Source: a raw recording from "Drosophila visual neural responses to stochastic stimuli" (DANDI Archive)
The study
The authors altered ion channel expression in single cell types of the fly motion-detection circuit and asked how the timing of excitatory and inhibitory inputs sets the speed tuning of the direction-selective T4 and T5 cells. Mi1 is an excitatory medulla input to T4.

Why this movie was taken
It is one of many recordings of visual responses in control and manipulated flies, not chosen for its content. A living female fly with RNAi against the potassium channel slowpoke in Mi1 is imaged by two-photon microscopy (930 nm) in the optic lobe. One panel: GCaMP6f fluorescence in Mi1, brighter when calcium rises. The session used visual stimuli, but those shown during this clip are not stored. The clip is an excerpt (raw frames 8689-9468 of 11577), 4 averaged per frame, 195 frames, 0-59.69 s using 13 Hz (the series header says 3 Hz, taken to be an error). Scale not recorded. Frames appear already motion-corrected, so black margins and jumps can occur; 21 strongly shifted raw frames were moved back, lost parts left black. Smoothing 1 px, fixed contrast, no bleaching correction. Horizontal stripes or uniform flicker are probably stray stimulus light.

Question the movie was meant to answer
How does Mi1 calcium vary over time and across the field during a visual-stimulus session when slowpoke is knocked down in Mi1?

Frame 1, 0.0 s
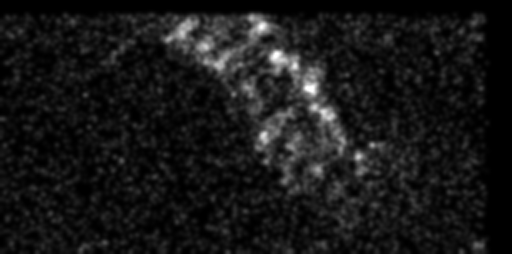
Mi1 neurons repeat roughly once per column across the fly's medulla, each carrying one point of the visual image through a neurite with arbors at several depths. From other work, light increments relieve Mi1 of glutamatergic inhibition from L1; the cell depolarizes in a graded way, calcium enters, and its terminals in layer M10 release acetylcholine onto T4 dendrites. T4 compares this excitation with differently timed inputs from neighbouring columns, so the speed of Mi1's rise and decay helps set T4's speed tuning. Slowpoke encodes the BK channel, a potassium channel opened by calcium and depolarization that normally helps repolarize the membrane. Knocking it down could prolong or reshape Mi1's calcium responses, although this clip has no control fly or stimulus record for comparison.

Here GCaMP6f picks out a curved band of Mi1 neuropil, with the strongest signal in separate clumps along its outer edge, a weaker row along the inner edge, and dim processes between. The two rows are probably arbors at different medulla depths, and the clumps probably belong to individual columns. Calcium appears uneven rather than uniformly high, but denser neurites or more indicator would also look brighter, so one frame cannot separate resting fluorescence from a visual response.

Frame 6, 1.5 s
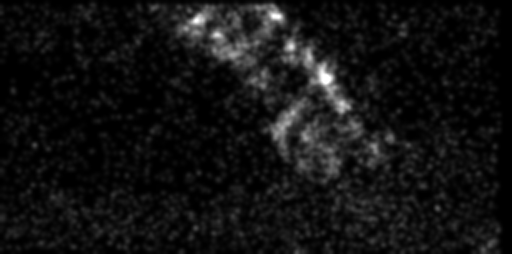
Mi1 shows no clear shared calcium response over this 1.5 s. The same outer clumps and inner arbors persist, and the brightest outer clump stays bright at the start and end. At 1.2 s the outer row loses both brightness and sharp edges, then recovers by 1.5 s; because the whole arbor pattern also shifts, brain movement probably smeared or defocused it, rather than calcium falling and rising in every column.

One outer clump beside the brightest is weaker from 0.6 s onward, which could be a local fall in calcium as one column's input changes, but a slight change of focal plane would do the same. Oblique processes between the outer and inner rows appear more continuous at times, supporting the earlier reading that single Mi1 neurites link arbors at two depths. Nothing here yet shows how slowpoke loss affects Mi1's rise or decay.

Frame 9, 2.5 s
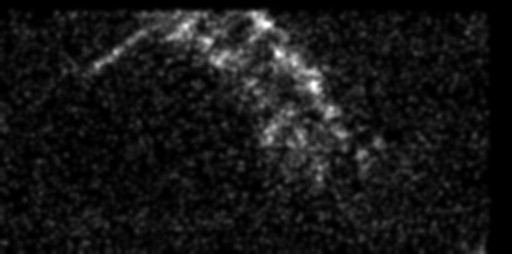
Mi1 shows no secure calcium response here. The fly's brain jolts mostly sideways within the slice, so fine structure comes and goes while the same arbors stay in place. At 2.2 s both rows smear together, and by 2.5 s they are sharper again in the same order, although the curved arbor on the inner side, continuous at 1.5 and 1.8 s, is broken into patches. A thin, straight process has meanwhile come into view running away from the inner end of the band, faint at 1.8 s and about three times brighter and crisp at 2.5 s. A neurite cannot grow that far in a second, so either a small change of depth brought it into focus or its own calcium rose briefly. It runs parallel to the oblique links between the rows, so it is probably a Mi1 neurite continuing along its column beyond the inner row, though it could be a fibre from another cell carrying the indicator.

Two neighbouring outer clumps are brighter at 1.8 s and dimmer by 2.5 s. Brief calcium entry in those columns is possible, but the rise coincides with the movement, so slowpoke's effect on Mi1 timing remains untested here.

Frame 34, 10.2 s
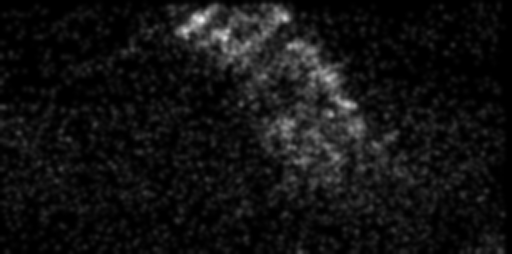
Mi1 calcium probably rises briefly in two separate parts of the field, while most columns stay steady. The clump at the band's inner end and its neighbour in the same row brighten together at 3.4 s, the neighbour nearly doubling within 0.3 s, and both are back near their earlier level by 4.6 s. The other arbors do not follow and the pattern stays in place, so a one-second calcium transient in one or two columns explains this better than movement. Both clumps are moderately bright again by 8.9 s.

The isolated arbor at the far end of the outer row is raised from about 6.2 to 8.0 s, and the faint processes running inward from it brighten too; both fall by 8.9 s. A whole column changing together would fit calcium in one Mi1 cell, although this rise is small and noisy, and a slight depth change could also scale one column.

By 10.2 s the curved inner arbor is diffuse, probably smeared by sideways movement, and only a faint trace lies along the straight process, which had vanished by 3.7 s. Without stimulus times these transients do not show how slowpoke loss alters Mi1 kinetics.

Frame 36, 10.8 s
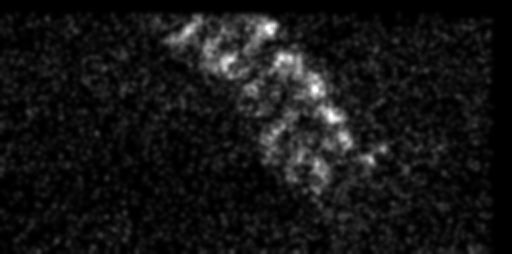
Mi1 calcium probably rises across many columns at once, as the fly's brain also stops smearing the image. Between 10.2 and 10.5 s the outer clumps and the uppermost arbors of both rows brighten together, and the band's total fluorescence climbs by about a quarter by 10.8 s. Sharpening alone only gathers the same light into smaller spots; at 1.2 s a stronger smear left the total almost unchanged. The clumps at the band's inner end do not brighten with the rest, so a general gain in focus or excitation is also a poor explanation. A shared visual input reaching many columns would fit, but a small change of depth could add to it and the stimulus is unknown.

By 10.8 s the outer clumps stand apart at fairly even spacing, as expected if each belongs to one medulla column. The isolated far-end arbor has brightened less clearly so far. The rise takes no more than about 0.3 s in the first columns, close to what GCaMP6f and this frame rate can resolve, so slowpoke's effect on Mi1 timing still cannot be read.

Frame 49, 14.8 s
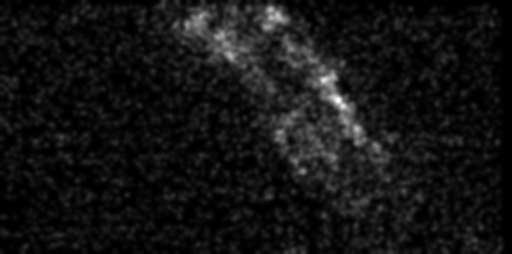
Mi1's raised fluorescence lasts about three seconds across much of the band and then falls in both rows together, as a shared calcium rise and decay would. From 10.8 to about 14 s the outer clumps and the curved inner arbor remain recognisable and bright. Within this plateau the far-end arbor and the processes running inward from it brighten together at about 11.4 to 12.6 s, by roughly half, and then fall. Outer and inner parts of one column changing together point to calcium in one Mi1 cell, more than to an arbor sliding in or out of the slice. The inner-end arbors dip at 12.9 s and recover, out of step with the rest.

By 14.8 s the outer clumps have merged into a narrow streak and the inner arbors are diffuse. Sideways movement explains the lost detail, but the band's total is also about a fifth lower, which smear alone would not cause. Calcium is therefore probably falling across columns, although a small depth change could contribute. Without the stimulus record, this decay cannot be compared with normal Mi1.

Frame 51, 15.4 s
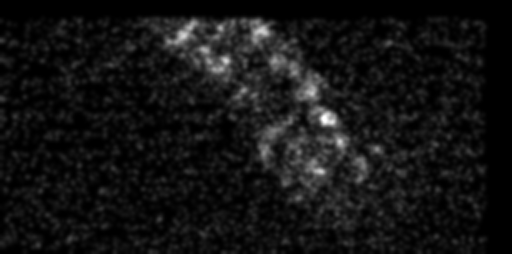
Mi1's arbors regain fine structure within about 0.6 s as the fly's brain settles, with no overall calcium rise: the band's total fluorescence is the same at 15.4 s as at 14.8 s. The outer row, a streak running along the band at 14.8 s, is dimmer and smeared at 15.1 s. By 15.4 s it separates again into column-like clumps, and the curved inner arbor re-forms.

One outer clump ends compact and intense. Sharpening explains much of this, but the arbor inward of it also brightens, while most other columns are still falling slightly from the earlier plateau. That column may therefore be holding its calcium for longer, with its outer and inner arbors changing together; a single sharp moment is weak evidence.

At 15.1 s, oblique streaks near the band's inner end cross between the two rows and are mostly broken into spots by 15.4 s. They follow the course of the links seen before, but movement across the band would draw similar lines, so this moment adds little to the case that single neurites join the two depths.

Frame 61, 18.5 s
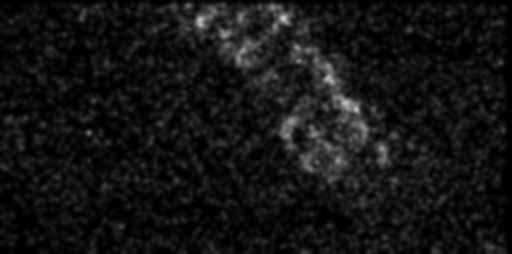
Mi1 fluorescence keeps falling across the whole band, probably because calcium is declining in many columns at once after the plateau at 10.8 to 14 s. Between 15.4 and 18.5 s the outer and inner rows each lose roughly a fifth, while the same arbors remain in the same arrangement, so lost focus is not the simplest explanation. The brightest outer clump drops sharply between 15.4 and 16.0 s and stays only moderately bright through 18.5 s. The arbor inward of it also weakens by then, but more slowly.

The straight process reappears at 16.0 s, is fainter at 16.3 s and is gone by 16.9 s. Its short life fits a brief change of depth, though a calcium transient in that neurite would look alike; the band's pattern hardly changes around it. The curved arbor is weak at 16.9 s and sharp again by 18.5 s, yet the band is no brighter, so recovered focus does not restore the earlier signal.

The decline over several seconds is slower than GCaMP6f itself requires. Fading visual input or prolonged depolarization after slowpoke loss could each cause it, and neither can be tested here.

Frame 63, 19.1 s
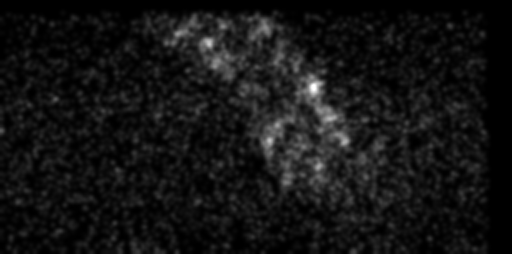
One Mi1 arbor in the outer row brightens far more than most of its neighbours, and the curved arbor inward of it brightens at the same moment, so a brief calcium rise in one column is plausible. At 18.8 s both rows are smeared by a sideways jolt. By 19.1 s they return in the same positions; the outer clump gains by almost half and its inner partner by about a third, while the band's total barely changes. General sharpening would not favour one column at both depths. It is seen at a single moment, however, and a slight depth change could also favour one column, so the event is not secure.

The isolated far-end arbor is weak, as it has been for several seconds.

The oblique streaks at 18.8 s run roughly along the direction the tissue shifts and are gone by 19.1 s. Those streaks are therefore probably motion smear, which does not exclude the fainter, steadier links between the rows.

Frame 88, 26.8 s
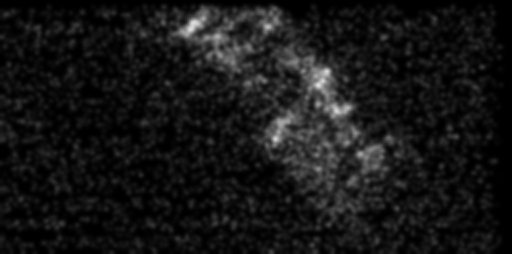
Mi1 fluorescence recovers slowly over these eight seconds in most columns, though unevenly, as calcium rising again across part of the field would do. The band's total climbs by about a third. The clumps at the band's inner end gain most, by about 70% from 20 to 26 s, and the outer clump that brightened at 19.1 s rises together with the curved arbor inward of it. Other outer columns gain less. The arbors keep their positions, so this is hard to explain by movement within the slice, although slow drift in depth remains possible.

The far-end arbor brightens briefly near 24.0 s and is weak again by 25.2 s while its neighbours stay up. At 25.5 s a neighbouring clump looks the sharper of the two, but sharpness varies with each jolt. Their different timing would fit separate column inputs.

By 26.8 s the outer clumps have broadened and the arbors between the rows have blurred, yet the band's total has not fallen, so this loss of detail is movement smear rather than a calcium decay. Slowpoke's effect on Mi1 timing remains unreadable.

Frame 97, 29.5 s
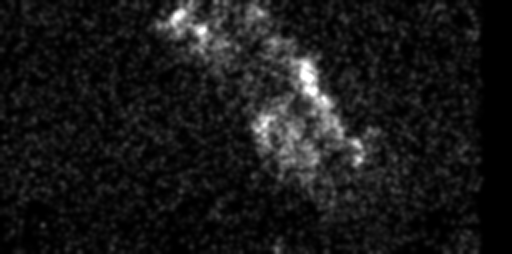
Mi1 calcium probably rises strongly in several columns in turn, in outer and inner arbors together. The end clump and the two outer clumps before it peak at about 27.1 to 28.3 s. The next clump along the row, already moderately bright, then overtakes them and peaks at 28.6 to 29.8 s, about 60% above its level before the rise. The curved inner arbor and the profiles beside it rise by about half and peak at the same time. By then the end clump is falling, and the clumps at the opposite end of the band are brightening by 29.2 s.

An outer arbor and its inner partner rising together, while other columns follow a different course, is what calcium entering one Mi1 cell at both depths should look like. The arbors also stay in place, so movement is a weaker explanation, although a small depth change can still scale one column. The ordered peaks would fit a slow visual feature crossing neighbouring columns, but that is a guess without the stimulus. Prolonged depolarization after slowpoke loss could lengthen such a response, as could continued visual input; without a control fly seeing the same stimulus this clip cannot separate them.

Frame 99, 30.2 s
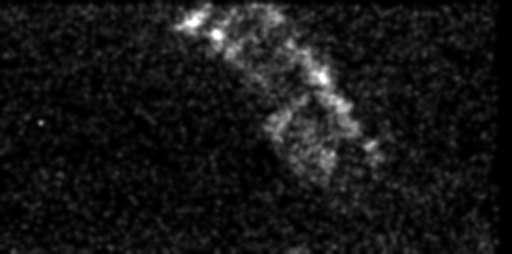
Mi1's raised calcium in the brightest column is probably ending. The outer clump is still intense at 29.8 s and about a fifth dimmer by 30.2 s, and the curved inner arbor and the profiles beside it fall by about the same fraction. The clumps at the band's inner end stay bright or gain slightly, which argues against a general loss of focus. The brain shifts again and the outer row becomes a more continuous chain, so part of the change may be movement. A fall over a few tenths of a second is within reach of GCaMP6f, but with no stimulus time it is not a measure of Mi1 decay without slowpoke.

At 29.8 s, a straight oblique process runs from beside the bright clump to the curved inner arbor, and by 30.2 s it is patchier but still partly present. Motion smear runs in a similar direction, but this line is longer than the visible shift and the bright clump is not drawn out with it. A real Mi1 neurite linking two depths is therefore plausible here, and it would explain why these two arbors brighten and dim together.

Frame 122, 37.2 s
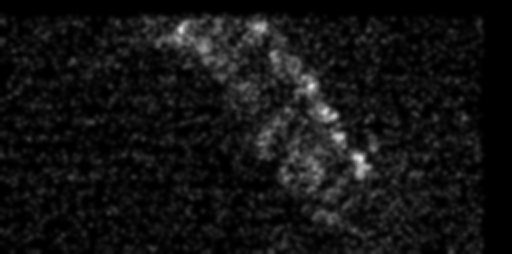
Mi1's strongest signal shifts along the outer row over these seven seconds as different columns dim and brighten, probably through their calcium, with slow drift in depth as an alternative. The long-bright outer clump loses about a third, and the curved inner arbor falls with it, most steeply in the first second. The far-end arbor, weak at 31.4 s, strengthens from 32.6 s and is the brightest outer arbor at 36.0 and 37.2 s, while the processes running inward from it brighten modestly too. The clumps at the band's inner end have dimmed by 37.2 s. A slow tilt could give opposite changes at the two ends, but the arbors keep their pattern, and matching changes at two depths within a column favour calcium. The slow climb would have to reflect slowly changing input, since GCaMP6f is much faster.

The straight process returns faintly at 36.0 s and is gone at 37.2 s, when the outer row sharpens into evenly spaced, column-like clumps while the curved inner arbor stays faint. A faint link from that arbor toward the outer row recurs, clearest at 33.8 s, supporting a real Mi1 neurite. Slowpoke's effect remains unreadable.

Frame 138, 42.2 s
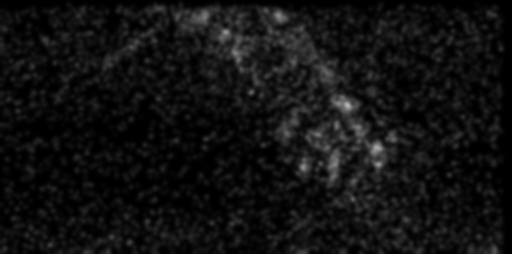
Mi1 fluorescence falls in every column to its lowest level so far, probably through a shared drop in calcium together with a small change of depth. From 37.2 to 40.6 s both rows dim, the middle outer clump and the curved inner arbor inward of it most clearly, and the band's total is down by about a quarter to a third. The outer row turns diffuse at 38.2 s through a brief sideways smear, but the dimming continues after sharper moments return, so smear is not the cause.

The straight process appears faintly at 38.8 s, is bright at 39.4 and 40.6 s, and is fading by 41.2 s. Its crispness argues against bleaching or general signal loss, and its stay of about two seconds, longer than before, suggests that the slice did shift somewhat. The arbor pattern is nevertheless still the same, with less crisp detail near the process, so the shift was probably small. At 41.2 s the process shares the plane with several outer clumps, so the two are not strict alternatives.

By 42.2 s two short profiles have sharpened between the rows, perhaps Mi1 neurites or arbor branches, and two outer clumps are distinct. The outer row still lacks its 37.2 s brightness. Calcium and depth cannot be separated fully, so slowpoke's effect cannot be read.

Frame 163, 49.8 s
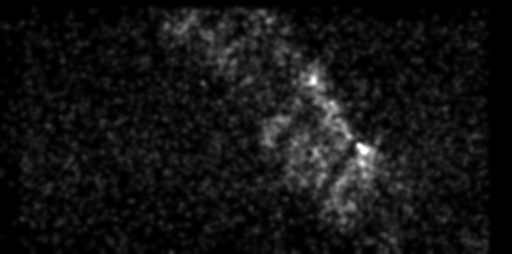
One Mi1 column at the far end of the band switches to a high, sustained level, probably through calcium entry in that cell. Until 45.5 s its outer clump is modest, and at 44.6 s both rows are smeared. At 45.8 s the clump is about twice as bright, within 0.3 s, and the oblique process and inner arbor inward of it rise about two and a half times with it. All three stay bright through 49.8 s, while the neighbouring outer clumps gain only slightly at the step. A jump confined to one column, at both depths and in the process between them, is what calcium in one neuron would give. A small depth change could also bring that column into the slice, so this is probable rather than certain. Steady input to that column, or poor repolarization after slowpoke loss, could keep it high.

The curved inner arbor and its outer partner also climb slowly, and by 49.8 s that outer clump is the brighter of its neighbours.

At 48.6 s the thin process runs obliquely from the brightest clump toward the inner row. A short piece lies near this path at 46.2 s, and a broader trace remains at 49.8 s. Because neighbouring clumps are compact at 48.6 s, motion smear is unlikely, so this is probably a Mi1 neurite joining arbors at two depths.

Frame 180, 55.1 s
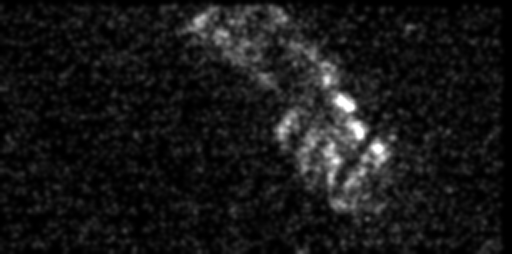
The two Mi1 columns beside the end column now brighten as well, probably through calcium. Between 50.2 and 51.1 s their outer clumps and the spot inward of them rise together by roughly a third or more, while the end column, already high, changes little in its outer clump. By 51.7 s the second of these clumps is already weakening. Both are dimmer from 52.3 to 53.5 s and then rise again by 55.1 s, with the inner spot following. Part of that dip is smear, since the clumps soften and then merge into streaks by 54.2 s, but it is also present in frames where they are separate. Repeated visual input to neighbouring columns would give such paired rises; a small depth change remains possible.

Comparing the two sharp moments, the outer clump just before the one at the row's end is about a third stronger at 55.1 s than at 51.7 s, while the spot between the rows is about the same.

The oblique process from the end clump toward the inner row is traceable at most of these moments. At 52.3 s it is a thin, winding line, which simple motion smear would not draw, strengthening its reading as a Mi1 neurite joining two depths. Slowpoke's effect on Mi1 timing remains unreadable.

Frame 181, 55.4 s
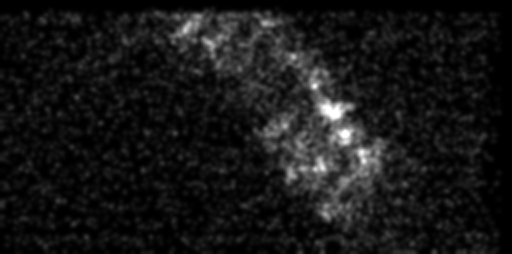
Mi1's arbors lose fine structure within 0.3 s as the fly's brain moves sideways, but the band's total fluorescence does not change, so calcium has not measurably fallen across the columns. The outer clumps are displaced together and keep their order and rough spacing, while the curved inner arbor turns diffuse and the oblique process from the end clump breaks into faint patches. Neurites cannot remodel that fast, so the brightest clump's change from a compact bar to a forked shape probably reflects movement within the averaged frames.

The brightest clump stays intense and the clump beside it is smaller and rounder but nearly as bright; both columns therefore keep the raised level they reached just before. The end clump looks weaker and split, yet the light summed over its surroundings is about the same, so its signal has probably been spread rather than lost. Calcium remaining high in these three columns is the simplest reading. A single 0.3 s step says nothing about Mi1 decay without slowpoke.

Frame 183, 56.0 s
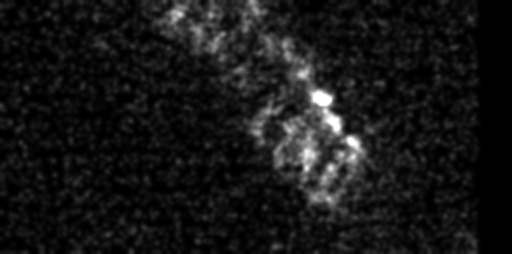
Mi1's arbors come back into sharp view within 0.6 s as the fly's brain settles, with the band's total fluorescence unchanged, so the crisper outer row is the same signal gathered into smaller spots rather than new calcium entry. At 55.7 s the outer clumps draw out into a chain along the row and the inner arbors stay diffuse; by 56.0 s three clumps stand apart, the curved inner arbor re-forms and fine profiles sharpen between the rows. The brightest clump goes from forked to elongated to compact, supporting the earlier view that its fork came from movement rather than the neurite itself.

The end clump looks brighter at 55.7 s, before the inner arbors sharpen, but the light summed over its surroundings is steady, so this is not evidence of calcium entry in that column. The spot inward of the two bright clumps does gain by 56.0 s, which could be a small further rise in those columns. At 56.0 s a row of spots runs obliquely inward from the end clump, probably the Mi1 process traced earlier, now patchy. Slowpoke's effect on Mi1 timing remains unreadable.

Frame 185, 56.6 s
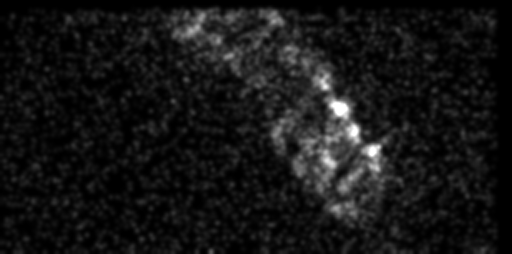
Mi1's three outer clumps stay bright, so the columns at this end of the band keep their raised level, while sideways movement again blurs the inner arbors. At 56.3 s the curved inner arbor and the profiles between the rows turn diffuse. By 56.6 s that arbor returns fainter than before, and the middle clump is smaller. The two clumps beside the end clump and the spot inward of them are all slightly dimmer, by about 15 to 20%, whereas the end column is not. A small calcium fall in those columns is possible, but smear could account for a change this small.

The oblique process from the end clump, a row of spots at 56.0 s, is now a more continuous strip running inward, and a short, faint line leaves the clump's outer side in roughly the same direction. The two neighbouring clumps are not drawn out that way, so this is probably neurite rather than smear. In other work, Mi1 cell bodies lie outside the distal medulla; if the outer row is the distal one, the line could be the fibre leading to a cell body. The straight process seen earlier leaves the inner side instead, so which row is distal is not settled. Slowpoke's effect remains unreadable.

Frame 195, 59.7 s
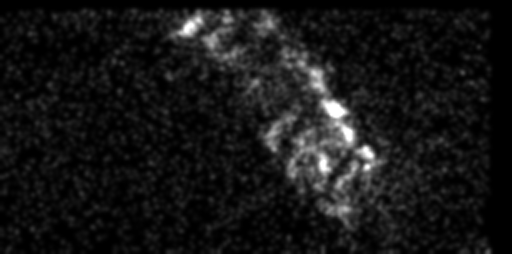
Mi1 ends the clip with calcium probably still high in the three columns at the far end, and rising at the band's opposite end. Both rows are smeared at 57.2 s, sharp at 58.8 s, smeared at 59.1 s and sharp again at 59.7 s; the band's total dips by about a tenth around 57.2 s and does not fall at 59.1 s, so most of the loss of detail is sideways movement. At the sharp moments the three outer clumps keep their order and strong signal, and the spot inward of them is bright too.

The oblique process returns beside the end clump each time, as a thin, nearly continuous line at 58.8 s, further supporting a Mi1 neurite joining two depths. The faint line on that clump's outer side does not clearly return, so my cell-body fibre suggestion gains no support.

The arbor at the far end of the inner row and its neighbour brighten by roughly 40% from 57.2 s, and the arbor is compact and bright by 59.7 s. They rise while the columns at the other end hold steady, so calcium entry there is plausible. Over this minute, shared rises and separate column events are both present, but without stimulus times slowpoke's effect on Mi1 timing remains unreadable.

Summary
Mi1 carries one visual point per medulla column. From other work, light increments depolarize it (PMC6079023), calcium enters, and its terminals excite T4 in M10, probably with acetylcholine (PMC5435463). Slowpoke (BK) normally helps repolarize cells, so its loss could reshape these signals.

Here GCaMP6f outlines two rows of column-like Mi1 arbors joined by oblique neurites. The fly's brain jolts sideways by a fraction of a column, which smears fine structure (1.2, 18.8, 55.4 s) but leaves the band's total nearly unchanged. The same arbors stay in place for the whole minute, so much of the brightness change is probably calcium. Many columns rise together near 10.5 s and stay high for about 3 s; the band then falls by over a third by 18 s, recovers, and rises again at 27–30 s. It is lowest near 40–45 s and about twice as bright at the end. Single columns also act alone: two clumps at the band's inner end at 3.4 s, one column at 28.6–29.8 s, the end column from 45.8 s, and its neighbours from 50.5 s. A straight process that comes and goes (2.5, 16.0, 39.4–41.2 s) suggests that depth also shifts a little.

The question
The movie answers this in part. Mi1 calcium probably varies at two scales. Slow changes of up to about twofold are shared by many columns, over several seconds. On top of these, outer and inner arbors of one column rise and fall together, on a different schedule from other columns: at 28.6–29.8 s an outer clump gains about 60% and its inner arbor about half, and at 45.8 s the end column roughly doubles within 0.3 s and stays high to the end. A depth change could scale one column, and probably contributes near 40 s, so this is not proof. Other recordings of the study, in a control and two slowpoke-knockdown flies, show clear rises of two- to threefold, often together in many arbors. Slowpoke's effect cannot be judged: stimulus times are missing, and the flies may have seen different stimuli.

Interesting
1. Outer and inner arbors of a column brighten together, and so does the oblique process between them (45.8 s; traced at 48.6, 52.3, 58.8 s). I am fairly confident that each set belongs to one Mi1 cell, whose calcium rises at both depths. Sparse labelling with a calcium-insensitive red reference would test this.

2. The end column stays high for 14 s after its step. Sustained visual input, poor repolarization without slowpoke, or a depth change could each do this; confidence in any one is low. Loss of slowpoke need not prolong activity: motor bursts were shorter in slowpoke-mutant larvae (PMC3628981). Timed local flashes in knockdown and control flies would separate these.

3. Columns peak in turn at 27–30 s, from the far end of the band toward the other. A slow visual feature crossing the field is a guess; the stimulus record, or mapping each column's receptive field, would settle it.

